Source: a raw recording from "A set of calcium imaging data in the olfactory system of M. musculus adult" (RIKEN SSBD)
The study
In vivo two-photon GCaMP imaging in adult mice of sensory neurons, their axon terminals in olfactory bulb glomeruli, and mitral/tufted cells. Activity is compared during nasal airflow (natural breathing, artificial sniffing or continuous flow) and during odors at several dilutions.

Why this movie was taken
It is one trial of a series pairing odors with continuous or periodic airflow. Here the labels suggest octylamine 1:100 with continuous airflow instead of sniff pulses; the odor itself may be pulsed. The signal is inferred to come from mitral/tufted dendrites in glomeruli; GCaMP variant not recorded. Both panels show the same 509 x 24 µm strip (0.66 µm per displayed pixel). Top: fluorescence in gray, fixed contrast, lightly smoothed. Bottom: dF/F against the mean of 47-52 s, 4 µm blur: black no change, red +30%, yellow +80%, white +150% or more, blue -25%, cyan -50%. 207 frames, 0.106 s apart, each the mean of 3 scans, cover 47.0-68.8 s of a 76 s recording. Odor onset was not recorded; about 54 s is inferred from sampled trials of the series. No motion or bleaching correction, so drift can mimic change; detector offset is not subtracted. Individual glomeruli are not labelled.

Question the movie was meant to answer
Does calcium along this strip change around the presumed odor period under continuous airflow, and if so where, when and in which direction?

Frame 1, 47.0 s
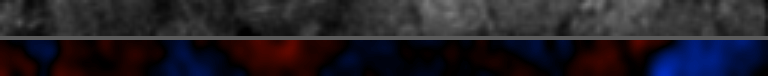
Mitral and tufted cells carry the olfactory bulb's output, and the calcium signal in this strip probably comes from their dendritic tufts inside glomeruli. Each glomerulus gathers axons from sensory neurons that express one odorant receptor. Those axons release glutamate onto the tufts, while periglomerular and short-axon cells shape and often suppress the response, so an odor can raise calcium in one glomerulus and lower it in its neighbor. Normally each sniff delivers odor and airflow in pulses, and in other work airflow alone excites the sensory axons of about half the glomeruli (reviewed in PMC13116878). Continuous flow takes away the sniff rhythm, so the trial asks what octylamine, probably arriving near 54 s, does to these tufts without it.

The network is now in its presumed pre-odor state, with uneven resting activity. GCaMP fluorescence is dim and mottled, with a few brighter patches of neuropil. One domain roughly 65 µm wide, about the size of a glomerulus, averages some 10% below its 47-52 s mean near one end of the strip, and nearly 20% at its lowest, while another, about half as wide, is 5-10% above its own. This suggests spontaneous or airflow-driven fluctuation that differs between glomeruli, although a single frame cannot exclude noise or tissue movement.

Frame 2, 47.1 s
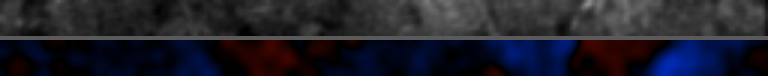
The tufts remain in their uneven resting state, about 7 s before the presumed odor, and nothing here amounts to a response. The glomerulus-sized domain near one end stays about 10% below its own baseline, and its neighbor and the domain further along stay slightly above theirs. These differences last across two frames and end at sharp borders, so they are not purely detector noise.

Another stretch of neuropil, about 45 µm wide and on the far side of that raised neighbor, slips to about 7% below its mean, and weak positive signal fades elsewhere. A drop within 0.1 s is fast for GCaMP, whose fluorescence falls only as calcium is pumped out and unbinds, but it is small and fills one compartment evenly while the tissue stays in place. A brief lapse in tonic input to that glomerulus is therefore plausible, with some noise added. Fluctuations of this size set the level that any odor effect will have to exceed.

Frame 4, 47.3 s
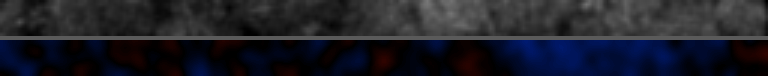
The mitral and tufted tufts are still at rest, and the contrast between neighboring domains is mostly gone within 0.2 s. The glomerulus-sized domain near one end recovers from about 10% below its mean to within roughly 3%, while its raised neighbor loses its excess and dips about 6% below baseline, most of that in the first 0.1 s. The other raised domain, further along, also fades to near its mean. What remains is a shallow deficit of about 7% spanning some 100 µm, wide enough for more than one glomerulus.

The tissue stays within about half a micron during this change, far too little for bright and dim neuropil to trade places across a border. Each compartment also changes evenly from edge to edge. Small, short-lived shifts in the tonic drive to individual glomeruli therefore fit better than movement, and in awake mice other work finds ongoing calcium fluctuations in glomeruli without any odor [PMC13116878]. The speed is close to what GCaMP can follow, so noise probably adds to it. An odor response should hold its place and sign for longer.

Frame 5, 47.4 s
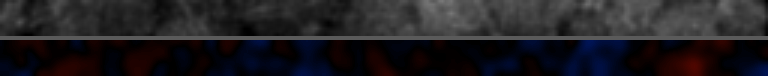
The tufts are still at rest, and the broad shallow deficit breaks up within a single 0.1 s step. Most of the neuropil in that stretch returns to near its mean, leaving only a patch a few percent low. Toward the end of the strip, a glomerulus-sized patch that was slightly below baseline now averages about 5% above it, and nearly 10% at its brightest. Faint gains and losses are scattered elsewhere.

A rise this quick is easily compatible with calcium, because GCaMP can brighten within about 0.1 s of a burst of dendritic spikes or glutamate input. A small spontaneous event in one tuft is therefore plausible, although its size is only two to three times the noise. The surrounding neuropil has not been displaced by as much as half a micron, so tissue motion is a weaker explanation.

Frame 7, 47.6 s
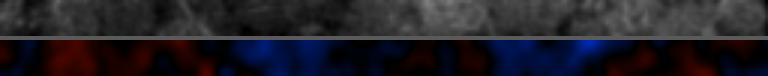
The mitral and tufted tufts are still at rest, with no local calcium event that lasts. The raised patch near the end of the strip, a possible spontaneous tuft event, first spreads sideways, then weakens and breaks up within 0.2 s, so if it was calcium it was small and brief.

Two separate stretches of neuropil, each roughly 50-65 µm wide, meanwhile drop to an average of 6-7% below their means, locally up to 15%, mostly in the first 0.1 s, and stay low. A patch about 30 µm wide near the opposite end rises by a similar amount. Distant domains moving in opposite directions argue against a shift of the whole tissue, and the neuropil texture keeps its place and sharpness. Independent fluctuation in the tonic drive to separate glomeruli is the simpler reading. A thin oblique process stands out more clearly as its own domain brightens, which probably reflects its calcium more than a change of focus.

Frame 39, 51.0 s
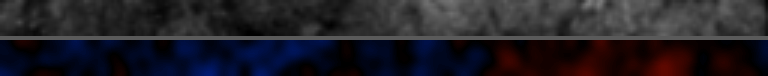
The mitral and tufted tufts are still at rest about 3 s before the presumed odor. The brighter neuropil domains keep much the same brightness and arrangement as at 47.6 s, so resting calcium has not visibly built up or declined.

Over these seconds calcium keeps rising and dipping by 5-15% in single compartments, each with fixed borders and nearly independent of the compartment beside it, as expected of glomeruli with separate sensory input. The clearest event fills a domain about 60 µm wide. It averages about 13% above its mean at 50.4 s, nearly 30% at its brightest, loses most of that in 0.1 s, falls below baseline by 50.6 s and is mildly raised again at 51.0 s. Bright puncta at its border and the interior rise and fall together while the tissue stays in place, so a brief spontaneous or airflow-driven event in one glomerulus fits better than breathing movement. The present split, a few percent low over much of the strip and a few percent high beyond it, is no larger than this ongoing flicker.

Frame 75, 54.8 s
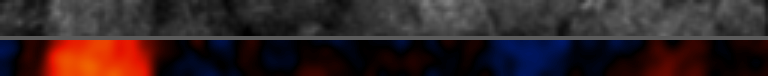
A single glomerulus has now been recruited, about when octylamine is expected. Over a domain roughly 70 µm wide, calcium goes from baseline at 54.7 s to about 35-40% above it at 54.8 s, several times the largest earlier fluctuation of the same domain. The whole tuft brightens in place with sharp borders while neighboring neuropil stays near rest, so tissue motion is an unlikely cause. Sensory axons sharing one receptor probably released glutamate synchronously onto these dendrites, with gap junctions and dendritic spikes perhaps helping the tuft fire together. Without a recorded odor onset, true latency and odor specificity remain open.

A second domain, about 45 µm wide and over 200 µm away, has been roughly 8% below its mean since about 54.5 s, before the other glomerulus rose. It had already sat about as low for some 0.8 s from 52.7 s, so this is within its resting fluctuation and is no evidence of inhibition by the recruited glomerulus. The domain near the far end averages about 14% up at 54.4-54.5 s but loses this within 0.1 s, a brief rise confined to one compartment like the earlier ones.

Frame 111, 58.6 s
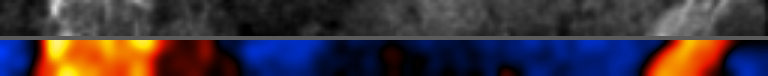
Several glomeruli are now responding together, each with its own time course. The one recruited at 54.8 s fires in repeated bursts: its tuft peaks 80-100% above baseline, falls nearly to baseline between peaks and is up about 60% again at 58.6 s, always within the same 70 µm borders. A central domain about 100 µm wide, one large glomerulus or two firing as one, reaches about 95% at 55.1 s and then bursts at the same spacing of about 0.6 s with steadily weaker peaks, down to about 20% by 58.2 s. Receptor adaptation or feedback inhibition could cause that decline. Glomeruli so far apart share one rhythm, within about 0.1 s of each other, which points to common input such as pulsed odor or breathing-linked airflow; independent bursting of external tufted cells would not keep them in step.

An oblique band about 40 µm wide near the far end responds most strongly. It leaps to about 90% at 54.9 s, reaches the top of the display at 150% by 55.1 s, stays there for more than a second and decays with small ripples to about 50% at 58.6 s. Fine processes stand out there because active dendrites are bright; the tissue around it shifts by less than a micron.

Two other stretches of neuropil, one about 65 µm wide between the active glomeruli and one at the edge beyond the first tuft, settle 10-15% low from about 56 s and remain there. Their resting dips were far shorter, so inhibition or loss of tonic drive is likely.

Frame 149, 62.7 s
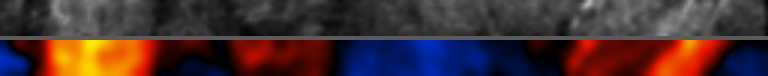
The shared rhythm stops and the circuit switches to a different pattern. The first recruited glomerulus keeps bursting every 0.6 s, with peaks falling from about 75% to 55%, and makes its last burst, about the tenth, at 60.5 s. The central domain bursts in step, near 20%, and ends with it. Both then go quiet together: the first tuft dips about 10% below baseline from 60.9 to 61.4 s, while the central domain falls to 18% below and is still about 12% low at 62.7 s. From about 61.6 s the first tuft climbs smoothly, without bursts, from about 30% at 61.9 s to nearly 60% above baseline.

A neighboring domain, about 65 µm wide, does the reverse of the central one. It leaves its 10% deficit as the bursts end, crosses baseline near 61.5 s and is 10-20% high by 62 s. Release from inhibition could raise it, and active suppression could hold the central tuft down. In other work, odor offset turns excited mitral and tufted tufts off and suppressed ones on [PMC13066794], so odor ending near 60.8 s would explain the switch, but no odor timing was recorded. Uniform bleaching cannot explain these opposite changes.

The oblique band has declined to 30-50% up. Beside it another domain averages about 25% at 62.2 s, returns to baseline by 62.4 s and recovers partly. Its border puncta and interior rise together without displacement, so it is probably firing on its own schedule, which the first glomerulus does not follow.

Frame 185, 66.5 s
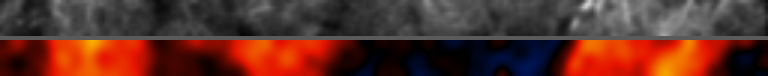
The glomeruli are now diverging in time: the first one recruited is easing off while its neighbor becomes more active. Within the same 70 µm borders, the first tuft holds about 50-60% above baseline until 64.5 s, then declines to just under 40%, with no return of its bursts. Receptor adaptation, presynaptic inhibition of sensory axons or a fading after-response could explain this, but odor offset was not recorded. The neighboring domain rises from about 15% to about 33%, which strengthens the case for delayed recruitment.

Central neuropil recovers from about 12% low to baseline over the same period, and the stretch at the edge beyond the first tuft, also suppressed earlier, goes from about 8% low to 8% high. Bleaching would not reverse, so waning inhibition is plausible. Other domains, including one beside the central tuft and one at the far end, stay several percent low for most of this time, so the recoveries and the neighbor's rise are not a baseline shift shared by the whole field.

Beside the oblique band, the punctate domain rises repeatedly to 25-35%, falls to baseline near 65.4 s and is back at about 35%. The band fluctuates between about 15% and 55% at different moments, so the two are probably separate tufts, each with its own irregular input.

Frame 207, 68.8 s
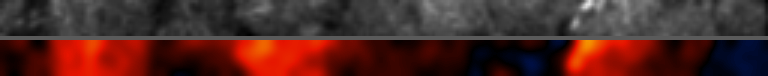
The two recruited glomeruli still hold raised calcium as the displayed period ends, about 14 s after the first response. The first tuft has eased from just under 40% to 25-30% above baseline within unchanged borders and stays free of bursts. Its neighbor stays near 30%, fluctuating by several percent, so the two have converged. Waning sensory drive or adaptation in the first tuft is plausible, but without a recorded odor offset, afterdischarge and sustained odor drive cannot be separated.

The oblique band swings from about 35% up at 68.4 s to near baseline at 68.7 s, while the adjoining punctate domain climbs to about 37%, with its border puncta near 60%. The band's fine process fades with its signal, but the tissue there moves by less than half a micron, and the fall is about as fast as those between the first tuft's earlier bursts. A brief calcium event ending in the band's own dendrites is therefore more likely than breathing movement, although a small change of focus is not fully excluded. The central domain is now a few percent above baseline, so its long deficit has ended; other nearby patches are less than 10% low, too little to argue for inhibition at this point.

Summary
Odor receptor neurons sharing one receptor converge on a glomerulus and excite mitral and tufted dendrites there, while local interneurons shape and limit the response. From 47.0 to 54.7 s these tufts, the presumed signal source, showed no response that lasted. Brief rises and dips of 5-15% stayed within fixed, glomerulus-sized compartments that varied almost independently, with no matching tissue movement, so most are probably resting calcium activity plus some noise.

At about 54.8 s one glomerulus, roughly 70 µm wide, switched on, followed within 0.1-0.2 s by a central domain about 100 µm wide and an oblique band near the far end. The first burst about ten times until 60.5 s, every 0.6 s. The central domain burst in step, falling from 95% to about 20%. The band exceeded 150% and then decayed slowly. A neighboring domain and the edge of the strip sat about 10% and 15-20% low meanwhile. Near 60.8 s the pattern turned over: the first tuft dipped below baseline until 61.4 s and then rose to a smooth plateau of 50-60%, down to 25-30% by 68.8 s; the central domain dropped to 18% below and recovered over about 5 s; and the neighbor rose to about 30%.

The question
Yes, calcium changes in both directions, glomerulus by glomerulus. From about 54.8 to 60.8 s it rises in the first glomerulus, the central domain and the oblique band, with weaker rises beside the first glomerulus, and falls in the neighbor and at the edge (58.6 s). After about 60.8 s it falls in the central domain, while the first glomerulus and the neighbor rise (62.7-68.8 s). The decreases last for seconds, against a lowest pre-odor 4 s mean near 2%, and they recur in the same places in a second continuous-flow trial, so they are secure as events; that inhibition causes them is likely but not shown. The same start and turnover, within about 0.2 s, occur in two trials with periodic airflow, which suggests an odor period of about 6 s ending near 60.8 s. Odor timing was not recorded and there was no blank or airflow-only trial, so latency and odor specificity remain open.

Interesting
1. The pattern turns over near 60.8 s: the central domain goes from high to low, the neighbor from low to high, and the first glomerulus from bursts to a plateau. Other work finds that odor offset inverts the glomerular pattern in this way [PMC13066794]. The turnover is clear and repeatable; odor offset as its cause is probable. Recording valve, flow and odor concentration together, with several odor durations, would test it.

2. Bursting at 0.6 s spacing appears despite nominally continuous flow, only between about 54.8 and 60.8 s. It is shared by separate glomeruli, keeps nearly the same timing in the repeat trial, and matches the 0.6 s artificial sniff of the periodic trials. Pulsed odor is therefore the likeliest pacemaker, and free-running external tufted cell bursting or breathing less likely. Measuring odor at the nose and imaging sensory terminals would settle it.

3. Airflow changes how the same glomerulus reads the odor. Under periodic airflow the first glomerulus gives one brief burst and then sits about 12% low until the turnover, instead of ten bursts, while the domain beside it responds more strongly. Before odor, the central domain follows the 0.6 s sniff only under periodic flow. Airflow-sensitive sensory input or added inhibition could explain this. The difference holds in two trials of each kind; the mechanism is a guess. Imaging sensory terminals and silencing short-axon cells would help.

